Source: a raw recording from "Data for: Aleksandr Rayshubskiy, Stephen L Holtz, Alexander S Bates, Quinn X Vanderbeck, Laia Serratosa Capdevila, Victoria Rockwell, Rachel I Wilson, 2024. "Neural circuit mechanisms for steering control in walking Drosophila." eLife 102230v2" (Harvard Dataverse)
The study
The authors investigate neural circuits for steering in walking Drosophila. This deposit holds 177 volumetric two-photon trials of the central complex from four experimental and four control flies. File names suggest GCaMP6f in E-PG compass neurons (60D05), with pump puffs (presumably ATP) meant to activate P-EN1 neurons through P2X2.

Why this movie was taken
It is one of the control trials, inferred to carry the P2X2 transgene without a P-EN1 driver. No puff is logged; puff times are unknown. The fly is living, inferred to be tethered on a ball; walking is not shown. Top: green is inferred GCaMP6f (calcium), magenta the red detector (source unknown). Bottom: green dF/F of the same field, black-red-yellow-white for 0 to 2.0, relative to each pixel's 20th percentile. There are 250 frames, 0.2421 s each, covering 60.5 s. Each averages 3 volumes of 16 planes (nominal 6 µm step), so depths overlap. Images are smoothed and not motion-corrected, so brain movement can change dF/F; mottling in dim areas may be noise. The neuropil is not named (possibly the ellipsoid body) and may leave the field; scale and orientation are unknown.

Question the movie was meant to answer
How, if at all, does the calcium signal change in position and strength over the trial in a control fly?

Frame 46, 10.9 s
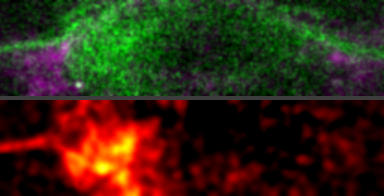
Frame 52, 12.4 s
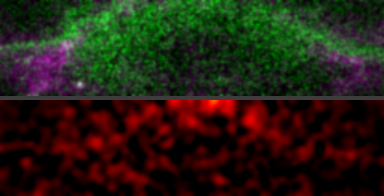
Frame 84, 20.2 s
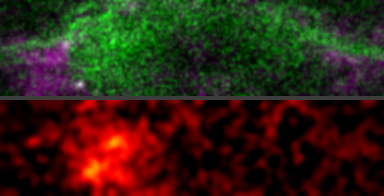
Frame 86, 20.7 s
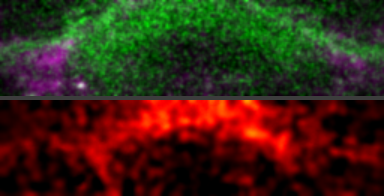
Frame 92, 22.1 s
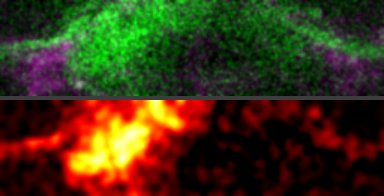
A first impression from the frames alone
Lateral processes brighten with a strong side bias that follows the bump's flank, but not strictly. The frames show the process beside the starting flank reaching high dF/F at 10.2, 10.9, 22.4, 24.1 and 25.8 s, when that flank is active, while the opposite process is weaker. At 32.8 s, with the bump on the far flank, the far process is the clearer one. Exceptions: both rise with the crest bump at 6.3 s, the far process rises at 24.1 s, and at 2.4 s the starting-side process is faintly raised during a far-flank bump. Established knowledge: E-PG neurons of neighbouring wedges project alternately to left and right, so a bump anywhere should recruit axons on both sides. A side bias is therefore not what a simple E-PG axon account predicts. Inference: the processes may be local arbors, another cell type in the driver line, or axons sampled at different depths on the two sides.

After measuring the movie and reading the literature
Compass-side nerve bundles hold separately tuned strands
The thin nerve bundles beside the fly's compass do not simply light up with the nearer side: in this fly both respond most to the same flank, and in two of the four bundles tested in two flies, neighbouring strands clearly follow different compass positions, as expected if they are the compass cells' own axons.

What could not be tested comes first: the decisive checks, plane-by-plane traces and fibre tracing, need raw volumes that are not available here. Each frame averages 3 volumes and 16 planes. That overlap can mix fibres from different depths and can create an apparent left-right imbalance in a region; it cannot easily make neighbouring strands switch at different bump positions.

Head-direction (E-PG) neurons carry a moving bump of calcium in the ellipsoid body and send axons outward to the galls. Neighbouring wedges alternate sides, so a bump should recruit both sides (established). The first reader saw the processes favour the active flank and thought this did not fit simple E-PG axons.

Part is real: the left process rises with left-flank bumps (r=0.92; 1.67 at frame 43, right 0.47). The rule is not. In four trials of fly 02, 29 left-flank events raised both processes (L 0.88, R 0.32), while 20 right-flank events of like amplitude raised neither much (0.01, 0.08), although R exceeded L in 16 of 20. The right process thus prefers the opposite flank, which excludes light from the adjacent one. This preference is specific to fly 02: flies 19 and 01 differ.

Splitting bundles across their width suggests why. In fly 02's left bundle the upper strand exceeded the lower in 28 of 29 left-flank events and 0 of 23 crest events, which came from three trials. Each of those trials showed the split in both halves. In fly 19's right bundle the upper strand led in 4 of 4 lower-right events and the lower in 2 of 3 top events, the third being a tie. Moving the mean image by the measured shifts reproduces almost none of this, but z-motion was not measured.

I read this as bundles of individually tuned E-PG axons, sampled unevenly (about 80%). Cell identity, target and the cause of uneven sampling are inferred. Against it, right-flank bumps recruit little on either side in fly 02, so another columnar or extrinsic type stays possible (about 13%). Only two bundles in two flies show strands clearly; fly 01 is unresolved.

The source-paper passages read do not mention these processes. The nearest opened paper, PMC9477501, gives the wiring that predicts tuned fibres. What is left as new is their activity, seen strand by strand. An ordered heading map in the tract is possible but weak (0.12): fly 02's right bundle does not show it.

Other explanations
Another cell type or local arbors (ER6, ExR6, PEG and others share EB and gall): about 13%. For: weak right-flank recruitment in fly 02. Against: strand-by-strand angle tuning and 60D05 described as E-PG. Another columnar type (PEG, E-PG_T) would also give tuned strands and is not excluded.
Out-of-focus light from the adjacent flank: about 2%; the right process follows the opposite flank and neighbouring strands differ.
Brain motion: about 3%; in-plane motion fails the simulation, but z-motion was not measured and red upper-strand signal weakly follows the left flank in main (r=0.34).
Strict ipsilateral-flank rule: about 1% for fly 02; fly 01 leans that way but is noisy.
Shared arousal or bump-strength signal: about 1%; equal-amplitude right-flank events give little.

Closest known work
Nearest: PMC9477501 (Hulse 2021; opened, passages). Same: 16 E-PG wedges alternate left/right in the bridge; each gall is innervated by only the left or right population; all E-PGs reach the gall, odd/even wedges going to dorsal/ventral gall. So each lateral bundle should hold fibres for many headings. Differs: anatomy only. Left as new: activity of the lateral bundle during a moving bump, split into strands.
PMC5440168 (Turner-Evans 2017; opened, passages): E-PG/R60D05 anatomy, and E-PG gall calcium imaged in dissected brain during P-EN activation; no heading tuning of lateral axons in the passages read.
PMC6283239 (Wolff 2018; opened, passages): names and catalogues E-PG; anatomy only.
PMC12279373 (source; opened, passages): same recordings, bump in EB only.
Wolff 2015 and Seelig & Jayaraman 2015 were not openable, so not tested.

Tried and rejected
Single-process regions as units: rejected, they mix strands. The paired red/blue stripe in the first crest map could have been motion: tested by regression and by moving the mean image. Fly 02 right bundle strands: a lower strand leaned to the crest in main and trial 9 (r 0.50, 0.69), weakly in 13 (0.26), not in 19 (-0.39): not claimed. Fly 19 left bundle map is weak and noisy: not claimed. Fly 01 strands not separable. Searches for in vivo gall calcium imaging returned nothing direct.

